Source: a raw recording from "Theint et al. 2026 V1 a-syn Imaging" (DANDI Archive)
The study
Lewy body dementias involve alpha-synuclein aggregates in cortical neurons and impaired visual perception. Thy1-jRGECO1a mice were injected in primary visual cortex (V1) with alpha-synuclein pre-formed fibrils, which seed aggregates, or a control solution, then imaged awake through a cranial window over the following months.

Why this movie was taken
It is one of many recordings of spontaneous or visually evoked activity, not chosen for its content and possibly uneventful. The mouse is awake, head-fixed, before a black screen, 3 months after injection; fibrils or control is not stated. Two-photon imaging of upper-layer V1; jRGECO1a brightens in neurons and their processes when they fire and does not report aggregates. Left: fluorescence, fixed contrast. Right: same field, dF/F against each pixel's 30th percentile in this clip, 0% black to +92% white, more smoothed, dim pixels damped; faint flickering grain is photon noise. Pixels 1.1 µm (each panel about 410 µm wide). 150 frames, 0.4 s apart, each averaging 4 raw frames (10 Hz), 0 to 59.6 s, an excerpt of a longer recording. Rigidly aligned in plane; motion in depth remains; bleaching uncorrected. View may be rotated or mirrored.

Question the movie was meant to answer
Which neurons and processes are spontaneously active without visual stimulation, how often, how strongly, and are they active together or separately?

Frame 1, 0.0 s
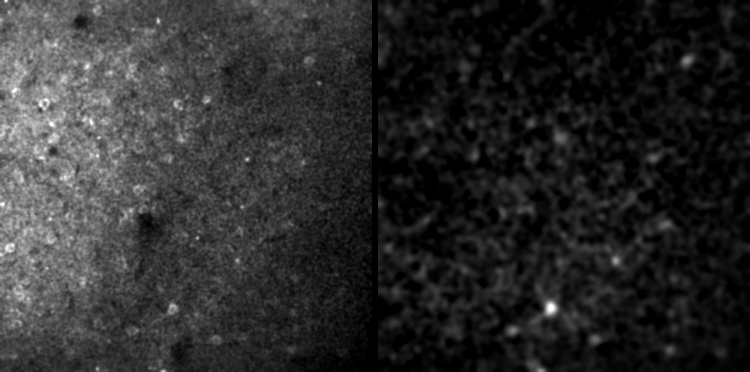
Excitatory pyramidal neurons in upper-layer V1 fill this field, carrying jRGECO1a under the Thy1 promoter. Their somata appear as small rings because the sensor is largely kept out of the nucleus, while the haze between them is neuropil, the mesh of dendrites and axons. Small bright points may be processes cut in cross-section, or sensor stored in lysosomes, where it accumulates in these mouse lines (PMC6181368) and no longer responds (PMC4846379). The dark patches are probably blood vessels, which lack sensor and shadow the tissue below.

When a neuron fires, calcium enters through voltage-gated channels, binds the sensor and brightens it; pumps and buffers then clear the calcium within about a second, so a burst outlasts its spikes. With only a black screen in view, firing should come mainly from recurrent cortical input, thalamic drive and arousal or movement. The experiment asks whether seeded alpha-synuclein aggregates alter this activity, but one clip of unstated treatment cannot answer that.

At this moment the population is mostly quiet. One ring-shaped soma near the lower edge stands far above its own baseline, so it was probably firing just before or as the clip began. A few other somata, including two of its neighbours, and a point-like process are weakly raised. Whether they are truly coactive needs later frames, since a single frame can't separate weak transients from noise or slow drift.

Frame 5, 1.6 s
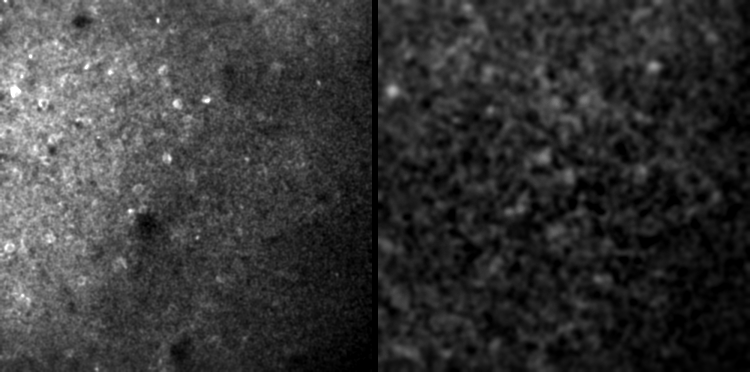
A few pyramidal neurons fire one after another in brief, staggered bursts, rather than as one synchronous population. The strongly active soma of the first frame climbs slightly further at 0.4 s, to about twice its baseline, then loses most of this by 1.2 s, as calcium clearance after a burst would do. One of its weakly raised neighbours, about 48 µm away, also sinks to baseline by 0.8 s like the tail of a smaller burst, so they may have overlapped. Meanwhile a soma near the tissue's brighter edge peaks at 0.8 s, another cell rises at 0.8 s and is still high at 1.2 s, and two adjacent somata overlap at 1.2 s.

By 1.6 s most of these peaks are gone, while the neuropil of the upper and middle field brightens by 6 to 10% in one 0.4 s step and the lower field hardly changes. Tissue structure between the active cells stays the same, so shared input to many fine processes is a likelier cause than a shift in depth. The edge cell that dipped at 1.2 s is raised again, perhaps a second short burst.

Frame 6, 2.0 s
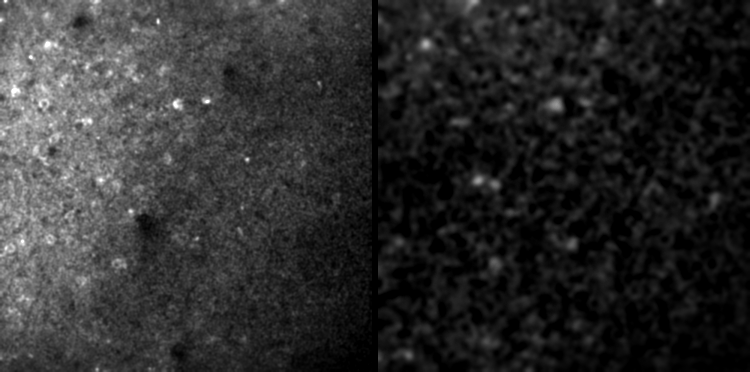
The neuropil rise across the upper field falls by about half within 0.4 s, and a different sparse set of somata stands out. Such a quick fall is within the sensor's reach, because in V1 neurons of Thy1-jRGECO1a mice its signal halves in roughly 0.11 to 0.18 s after activity stops (PMC6181368). A brief volley of input shared by many fine processes therefore fits. The tissue between active cells keeps its structure, so the plane has not visibly moved.

Somata fade and appear because resting cells are dim and become conspicuous only when calcium fills them. Two somata bright at 1.6 s drop back toward the haze, and another near the upper corner rises where little showed before. One soma of a bright pair brightens further while its partner dims slightly, so a short burst in that cell is plausible. Two small adjacent spots also rise together; they could be two coactive cells or parts of one. Only a rise followed by a gradual decay would establish these newest changes as transients.

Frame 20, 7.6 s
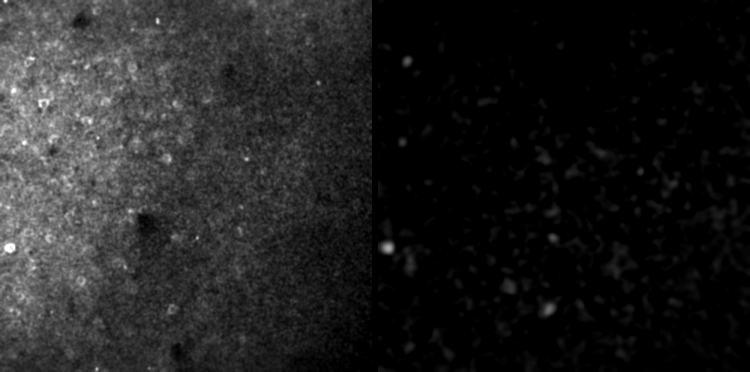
Pyramidal neurons take turns in bright bursts, several of them overlapping. A soma near the lower edge saturates at 2.8 and 3.2 s and is half down by 3.6 s. The soma just beside the small vessel then saturates at 3.6 and 4.0 s, dims through 4.4 s and is a weak ring by 5.6 s. Its onset and stepwise fall in place fit calcium entry during firing and clearance afterwards.

Other cells join it rather than merely coming into view. A soma about 70 µm away peaks at 4.0 s and is gone by 4.8 s, and the triangular neighbour about 40 µm away reaches roughly half the brightest level at 4.0 s. The lower soma that opened the clip fires strongly again at 4.4 s. Tissue structure between active cells stays constant through these changes, so the turnover of visible cells mostly follows their calcium.

The left member of the bright pair seen at 2.0 s fires again at 6.0 to 6.8 s while its partner barely changes. By 7.6 s most of the field is near baseline and the neuropil is dim. One soma near the edge, an ordinary ring at 2.0 s, is now filled and bright, probably newly active.

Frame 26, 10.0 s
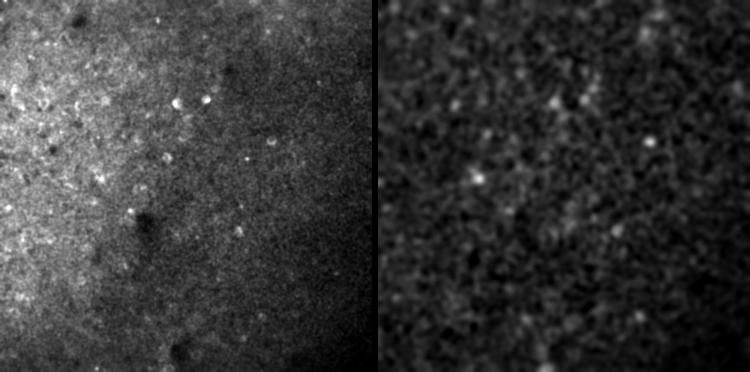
The pyramidal neurons keep firing in a sparse, staggered way, and this stretch gives a clear overlap between distant cells. The lower soma that opened the clip fires once more at 8.0 s. Two somata roughly 170 µm apart, both already visible as ordinary rings, brighten strongly at 8.4 s, stay high at 8.8 s and fade by 9.2 to 9.6 s. Fast onset and slower decay fit calcium entry and clearance in two bursts, but a single coincidence doesn't show shared input.

The edge cell bright at 7.6 s dims stepwise to a weak ring by 8.4 s, which supports a burst. Another visible ring flares at 9.2 s and has largely decayed 0.4 s later, so its burst was probably only a few spikes. A distant soma peaks at 9.6 s and is a dimmer ring by 10.0 s.

Two closely spaced somata stay raised, unevenly, from 8.8 s. At 10.0 s the neuropil brightens across the whole field by about 13% in 0.4 s as one more soma fires. The tissue keeps its structure, so a brief wave of shared synaptic input is likelier than a depth shift.

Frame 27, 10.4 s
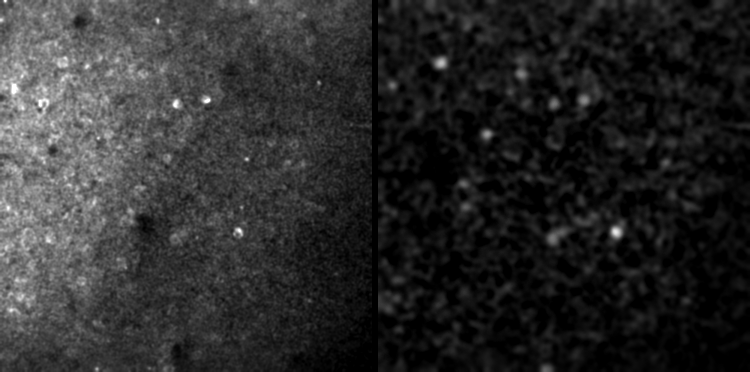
One pyramidal neuron about 100 µm from the central vessel is firing. Its soma is already raised at 10.0 s and becomes the brightest cell in dF/F by 10.4 s, in place, so calcium entry during a burst explains it well; a gradual decay would complete the case.

The neuropil rise more than halves within 0.4 s. That is fast, but compatible with a brief volley of input, since the sensor's signal in V1 cells of this mouse type can halve in under 0.2 s (PMC6181368). Over the same interval two somata bright at 10.0 s dim as their calcium clears, while a ring in the upper field goes from near baseline to strong dF/F, probably a new burst. The tissue between them looks the same, so these swaps do not need movement of the brain in depth.

The closely spaced pair stays visible and raised at about half the strongest level. Sustained or repeated activity is therefore plausible, but this interval doesn't establish synchrony.

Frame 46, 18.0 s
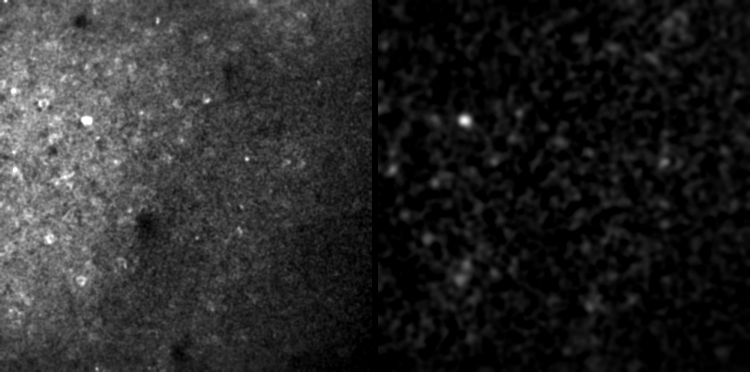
Pyramidal neurons keep taking turns, and the cell near the central vessel proves to be a repeat burster. It falls close to baseline by 10.8 s, saturates at 12.0 s and fires again at 16.4 s, each time returning to a weak ring. A lower soma peaks at 12.0 s too and takes more than 0.8 s to fade, suggesting continued spikes. The closely spaced pair separates, its left member dimming by 11.6 s while the right stays raised, so they are at least two cells with partly different drive. A soma at the central vessel's edge flares at 12.8 s and is near baseline 0.4 s later, a very short burst.

At 15.2 to 15.6 s many rings are visible yet dF/F is almost flat, so most cells are quiet. By 16.8 s the neuropil has recovered and several somata rise with it, one of which was also active at 14.0 to 14.4 s. One soma brightens from 16.0 s, peaks at 16.8 s, dips, and is intensely bright again at 18.0 s, so it fires at least twice about 1.2 s apart.

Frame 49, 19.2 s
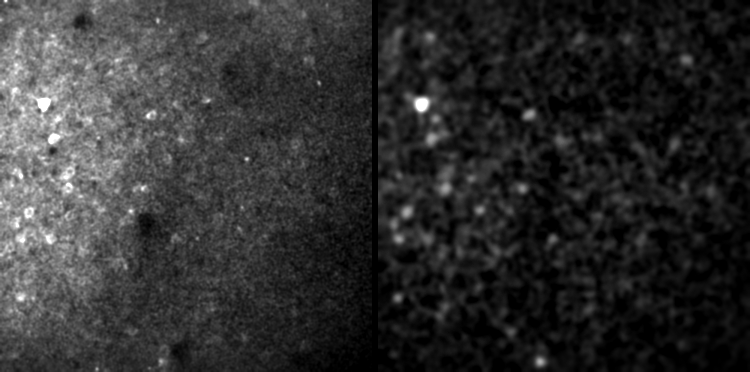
One pyramidal neuron's burst winds down and a small group of neighbours begins to fire. The intensely bright soma of 18.0 s loses about a third of its dF/F by 18.4 s and most of it by 18.8 s, as calcium clearance would produce.

The triangular soma above the small vessel, probably the cell noted at 4.0 s, climbs from near baseline at 18.4 s to more than half the display range at 18.8 s and saturates by 19.2 s. Its two neighbours rise with it. A soma about 24 µm away is already raised at 18.4 s and peaks at 18.8 s, and the one beside the vessel, about 40 µm away, goes from baseline to moderate dF/F by 18.8 to 19.2 s. Local coactivity is therefore plausible, although their peaks differ in size and timing; shared synaptic input or mutual excitation could produce it.

Several other somata rise at 19.2 s along with a neuropil increase of a few per cent. The tissue structure does not change, so these are probably weak bursts carried by the same upswing in input rather than cells moving into focus.

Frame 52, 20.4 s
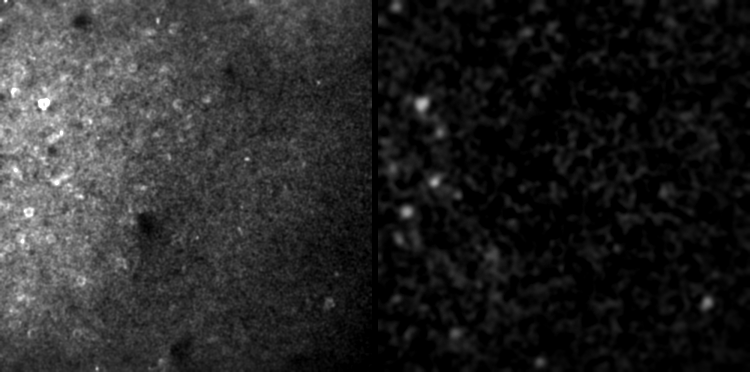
The triangular pyramidal neuron above the small vessel completes most of a burst. Its soma stays saturating from 19.2 to 20.0 s, looking broadest in dF/F at 19.6 s, then drops to a moderate level by 20.4 s. It is still sharply in view, with its darker nucleus visible again, so calcium clearance explains the fall. The plateau of at least 0.8 s suggests several spikes or repeated firing, though saturation hides its true peak.

The neighbour beside the vessel has already cleared most of its calcium by 19.6 s, so its burst was shorter, while the soma between them rises once more at 19.6 s before fading. Most other cells raised at 19.2 s dim as the neuropil signal subsides, as expected if a common upswing in input had brought them closer to firing. One lower ring stays moderately raised throughout, which suggests sustained or repeated activity. A distant soma on the dim side rises in two steps, at 20.0 and 20.4 s, to nearly twice its own baseline, a probable new burst.

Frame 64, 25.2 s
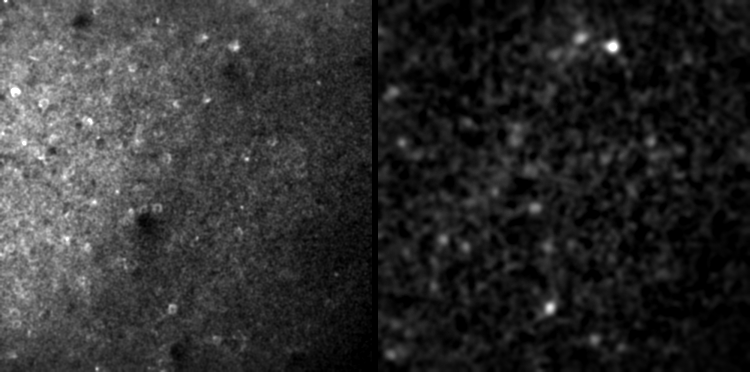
The pyramidal neurons keep taking turns. The triangular neuron is back near baseline by 21.2 s yet still in view, which completes its burst, and it rises moderately at 22.4 to 22.8 s. At 21.2 s almost every cell is quiet.

The soma beside the small vessel, the one that burst at 3.6 to 4.4 s, then fires again. It is a faint ring at 22.8 s, filled and saturating at 23.2 and 23.6 s, and a dim ring near baseline by 24.4 s. Visible before and after, it was loaded by a brief burst, while its triangular neighbour was already declining.

At 24.4 s two somata roughly 110 µm apart are bright together, and by 25.2 s both are weak rings. Calcium clearance fits. Four other somata also peak in that frame, but scattered, independent bursts would occasionally coincide to this extent.

At 25.2 s two somata near the upper vessel and the lower ring that opened the clip stand out. They were dim before because they were silent; the brightest rises within 0.8 s in tissue of unchanged structure, so these are probably new bursts.

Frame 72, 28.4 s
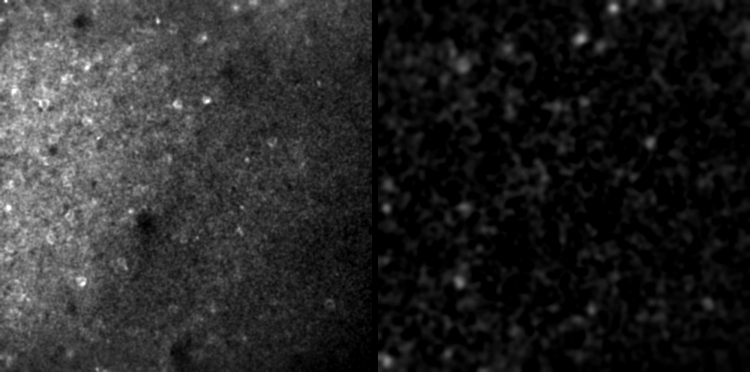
One pyramidal neuron about 100 µm from the central vessel fires a clear burst. Its soma is a faint ring at 25.6 s, filled and saturating at 26.4 s, slightly dimmer at 26.8 s and a weak ring near baseline by 27.2 s. It sits at the same place as the cell that fired at 10.4, 12.0 and 16.4 s, so one neuron bursts repeatedly at irregular intervals.

The lower ring bright at 25.2 s stays high at 25.6 s, dips, is raised again at 26.4 s and then fades while still visible, so it probably fired more than once. Its decay overlaps the other cell's burst, but their peaks are staggered.

At 27.2 s two somata near opposite edges brighten strongly. The upper one decays by 28.0 s; the lower stays saturating at 27.6 s and then dims, the course expected of calcium in two separate bursts. The neuropil peaks at 27.6 s, about 10% above baseline, and another soma fires with it, which points to a moment of stronger common input. By 28.4 s only a few cells are weakly raised, and the visible population is mostly quiet.

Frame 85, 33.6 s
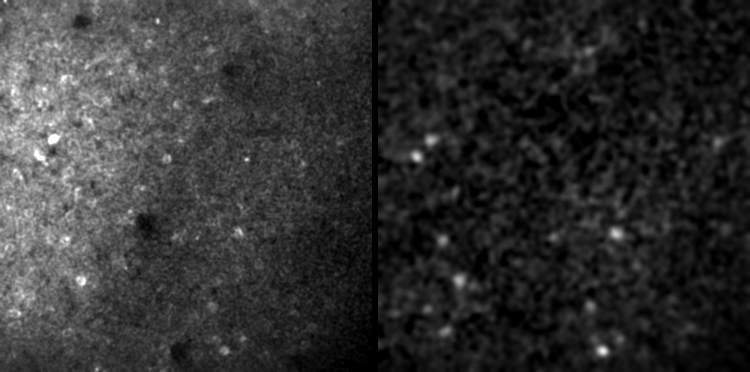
Pyramidal neurons keep firing sparsely in overlapping but staggered bursts. At 29.2 s many rings are visible while dF/F is almost flat, so the network is quiet. One upper soma is already strong at 30.8 s, saturates at 31.2 and 31.6 s, is still high at 32.0 s and falls away by 32.4 to 32.8 s. Holding for more than a second, it must have kept firing. Another, roughly 135 µm away, rises at 31.6 s, saturates at 32.0 and 32.4 s and is a weak ring by 32.8 s, so the two are active together for about half a second. The rest of the field stays near baseline at 32.0 s and the neuropil is low, so the overlap shows no wider synchrony.

By 33.2 to 33.6 s the neuropil rises 8 to 9% above its baseline and several somata brighten with it: two flanking the small vessel, about 25 µm apart, the repeat burster beyond the central vessel, and several lower cells, one strongly. Tissue structure is unchanged, so a spell of shared input that recruits a few cells explains this better than motion in depth.

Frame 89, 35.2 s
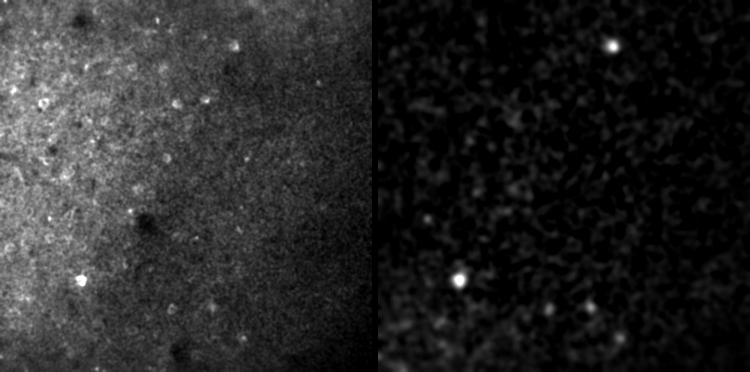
Pyramidal neurons in the lower field fire in an overlapping sequence. The first soma to rise is already high at 34.4 s, peaks around 34.8 s and falls to a moderate level by 35.2 s. It is still visible then, as calcium clearance would leave it. A weaker neighbour about 45 µm away rises and falls with it, making local coactivity plausible. A third soma, roughly 145 µm from the first, is a faint, near-baseline ring at 34.0 to 34.4 s, bright by 34.8 s and saturating and filled at 35.2 s. Continued spiking probably loads it as the first cell declines.

An upper soma is at baseline until 34.4 s, then strongly bright at 34.8 and 35.2 s, so it joins at the same moment as the third cell. It was dim only because it was silent. Most of the field stays quiet.

The cells flanking the small vessel and the one beyond the central vessel lose most of their signal by 34.0 s, as the neuropil rise halves. This quick fall suits short bursts riding on a brief common input.

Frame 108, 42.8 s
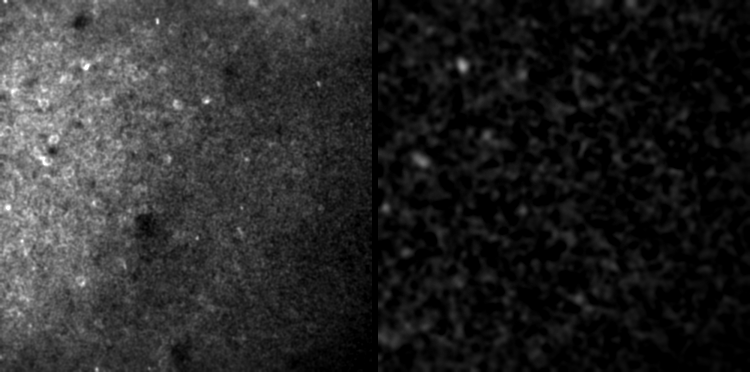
The pyramidal neurons finish one group of bursts, pass through a quiet spell, and then two cells fire together. The lower soma saturating at 35.2 s stays high to 36.0 s and declines through 36.4 s, its darker nucleus visible again; by 42.8 s it is a ring near baseline. So slow a fall suggests spikes continuing into the decay. The first lower soma fires a second burst at 35.6 s, and the upper soma's burst is over by 36.4 s.

The repeat burster about 100 µm from the central vessel saturates at 37.2 s, is half down at 37.6 s and has cleared by 38.0 s. At 40.4 to 40.8 s many rings are visible but dF/F is nearly flat and the neuropil is low, so most of the network is quiet.

At 41.2 to 41.6 s a soma on the far side of the small vessel is strongly bright. It lies about 26 µm from the cell that burst at 4.0 and 23.6 s, which stays near baseline, so this is a different neuron. It fades stepwise to 42.4 s. A soma by the central vessel, about 125 µm away, rises at 41.2 s, peaks at 41.6 s and falls over 0.8 s, so the two bursts do overlap.

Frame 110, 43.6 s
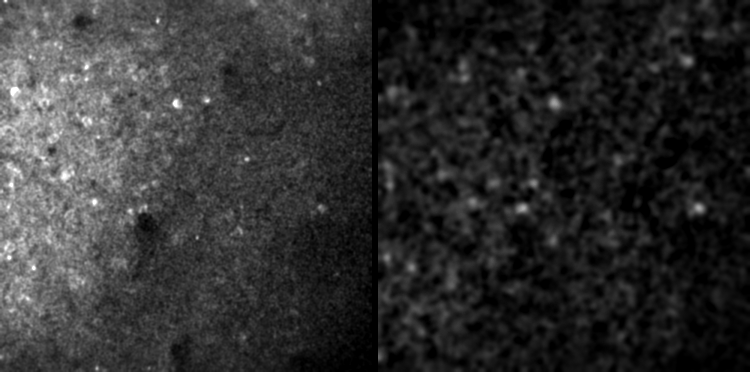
The pyramidal neurons stay mostly quiet, and the best candidate for new firing is one soma in the upper field, the left member of the closely spaced pair followed since 10 s. It is an ordinary bright ring at 42.8 s, moderately raised at 43.2 s and slightly higher by 43.6 s. Its partner about 35 µm away stays in view without a matching rise, which favours calcium entry in the one cell, though the response is modest.

The soma on the far side of the small vessel, active at 41.6 s, returns close to baseline by 43.2 s, the end of a decay that had already run for over a second.

By 43.6 s the neuropil brightens by about 5% across the field, and with it a cluster near the central vessel and a soma about 190 µm away on the dim side rise together from near baseline. The tissue between them keeps its structure, so a brief wave of shared input that recruits a few cells is likelier than refocusing, but no single-frame rise proves that the same input drives them.

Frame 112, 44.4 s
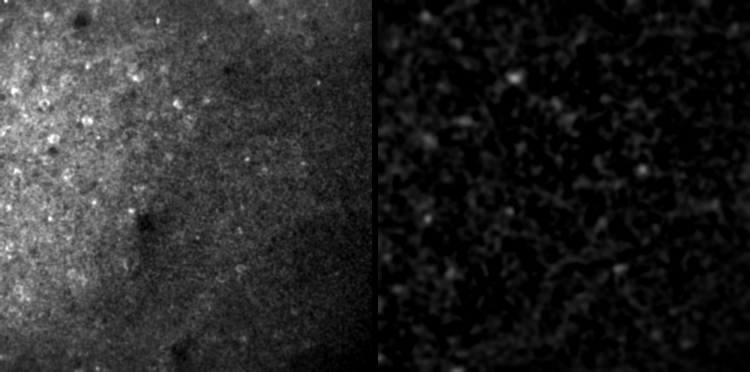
The pyramidal neurons settle back towards quiet, while one upper-field soma becomes the strongest new candidate. It is weakly raised at 43.6 s, moderately raised at 44.0 s and brighter by 44.4 s. A short burst loads a cell this way; it was hard to see before because a resting soma is dim.

About 55 µm away, the soma that climbed at 43.6 s falls by two thirds at 44.0 s yet stays visible as a dimmer ring. This fits a small, brief burst, part of its peak being the neuropil rise that ends in the same 0.4 s.

The cells that rose together at 43.6 s now part. The cluster near the central vessel is largely back to baseline by 44.0 s, whereas the dim-side soma stays bright then and has cleared by 44.4 s. If one input recruited them, it left them with bursts of different length. Beside the small vessel, the soma that burst at 4.0 and 23.6 s is only weakly raised.

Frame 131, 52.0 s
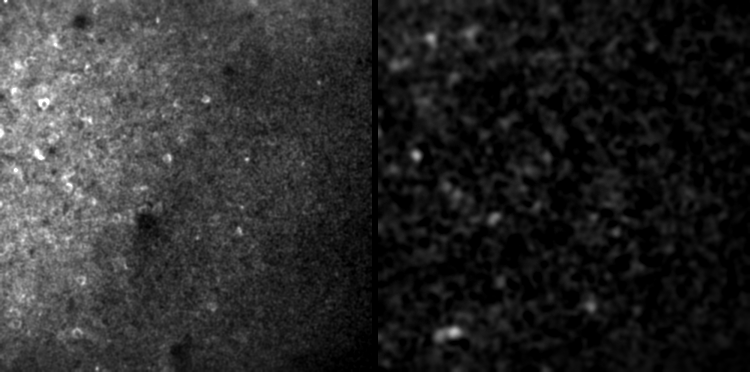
Two spells of firing surround a near-silent one. At 44.8 s two somata, about 135 µm apart, brighten strongly together and then dim. The triangular pyramidal neuron above the small vessel gives the clearest burst: a visible ring near baseline at 45.6 s, filled and bright at 46.8 s, half down at 47.2 s and a ring again by 48.0 s. The soma beside it and the one beside the vessel are moderately raised in the same frame, as at 19.2 s, so this small group again fires together, though unequally.

Activity then nearly stops: from 47.6 to 49.6 s dF/F is mostly almost flat and the neuropil is repeatedly at its dimmest, despite many visible rings. At 50.4 s the neuropil rebounds for about 0.4 s, and several somata fire with it. One near the upper vessel saturates, and one about 75 µm from the central vessel peaks then and is lower by 50.8 s.

At 52.0 s a soma flanking the small vessel and an adjacent pair in the lower field are bright. They were near baseline just before, and the tissue structure is unchanged, so short bursts are likelier than refocusing. The triangular neuron, sharply in view, stays low.

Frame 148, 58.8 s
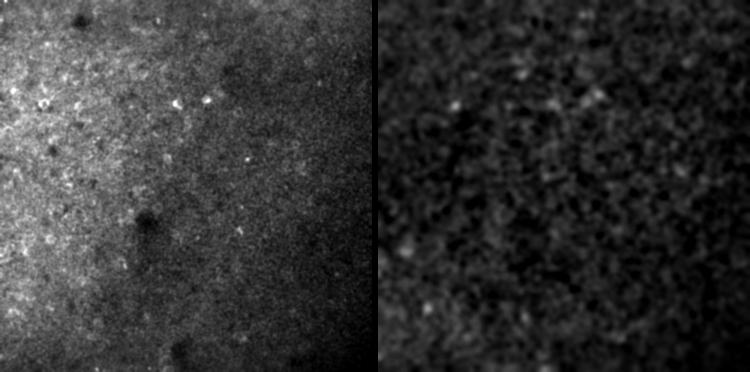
Sparse bursts continue, with several overlaps. A soma just below the central vessel saturates at 53.6 to 54.0 s and is half down at 54.4 s. As it declines, two somata near the lower edge, about 28 µm apart and roughly 155 µm away, become bright together at 54.4 s, and both are weak by 55.2 s. Their silence before and decay afterwards fit real bursts, so local coactivity is plausible.

The triangular neuron fires again: it begins to rise at 55.2 s, is filled and strongly bright at 55.6 s, is still raised at 56.0 s and near baseline by 56.4 s. The soma about 24 µm from it brightens in the same frame, as at 19.2 and 46.8 s.

The brighter lower-edge cell fires again at 57.6 to 58.0 s, about 3.5 s after its first burst. A mid-field ring is raised at 57.6 s, and a soma on the dim side peaks at 58.0 s. The cells bright at 52.0 s had cleared by 52.4 s. At 58.8 s the neuropil brightens by about 10% across the field in 0.4 s, probably shared input, while the triangular neuron stays low.

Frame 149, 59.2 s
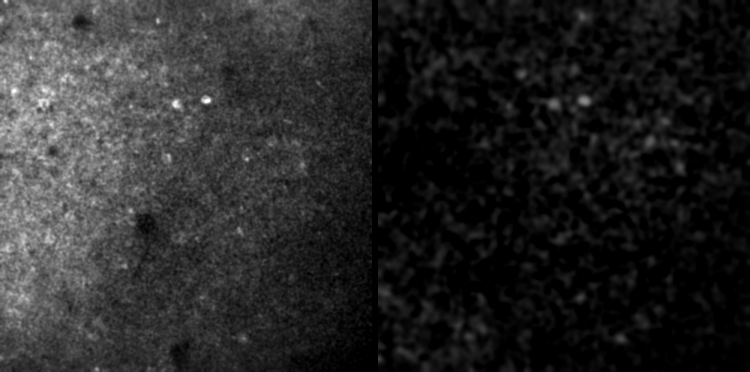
The pyramidal population falls back to near quiet, and the neuropil rise of 58.8 s is mostly gone within 0.4 s. This sensor can follow so brief an event, since its signal in V1 neurons of these mice halves in under 0.2 s (PMC6181368). A short volley of shared input is therefore a sufficient explanation. Tissue structure matches the rest of the clip well at 58.8 s and very slightly less at 59.2 s, so a small movement may blur this later moment but does not explain the rise itself. Several small raised spots, including two in the lower field and a soma near the triangular neuron, fade with it; they may have fired briefly, but one frame each is too little to tell.

The best candidate for continuing activity is one of two upper-field somata about 33 µm apart, both raised during the 58.8 s event. It becomes brighter and more filled while its partner declines slightly. A small calcium entry in the first cell is plausible, but no decay is seen yet, and the pair's shared brightness doesn't establish joint firing.

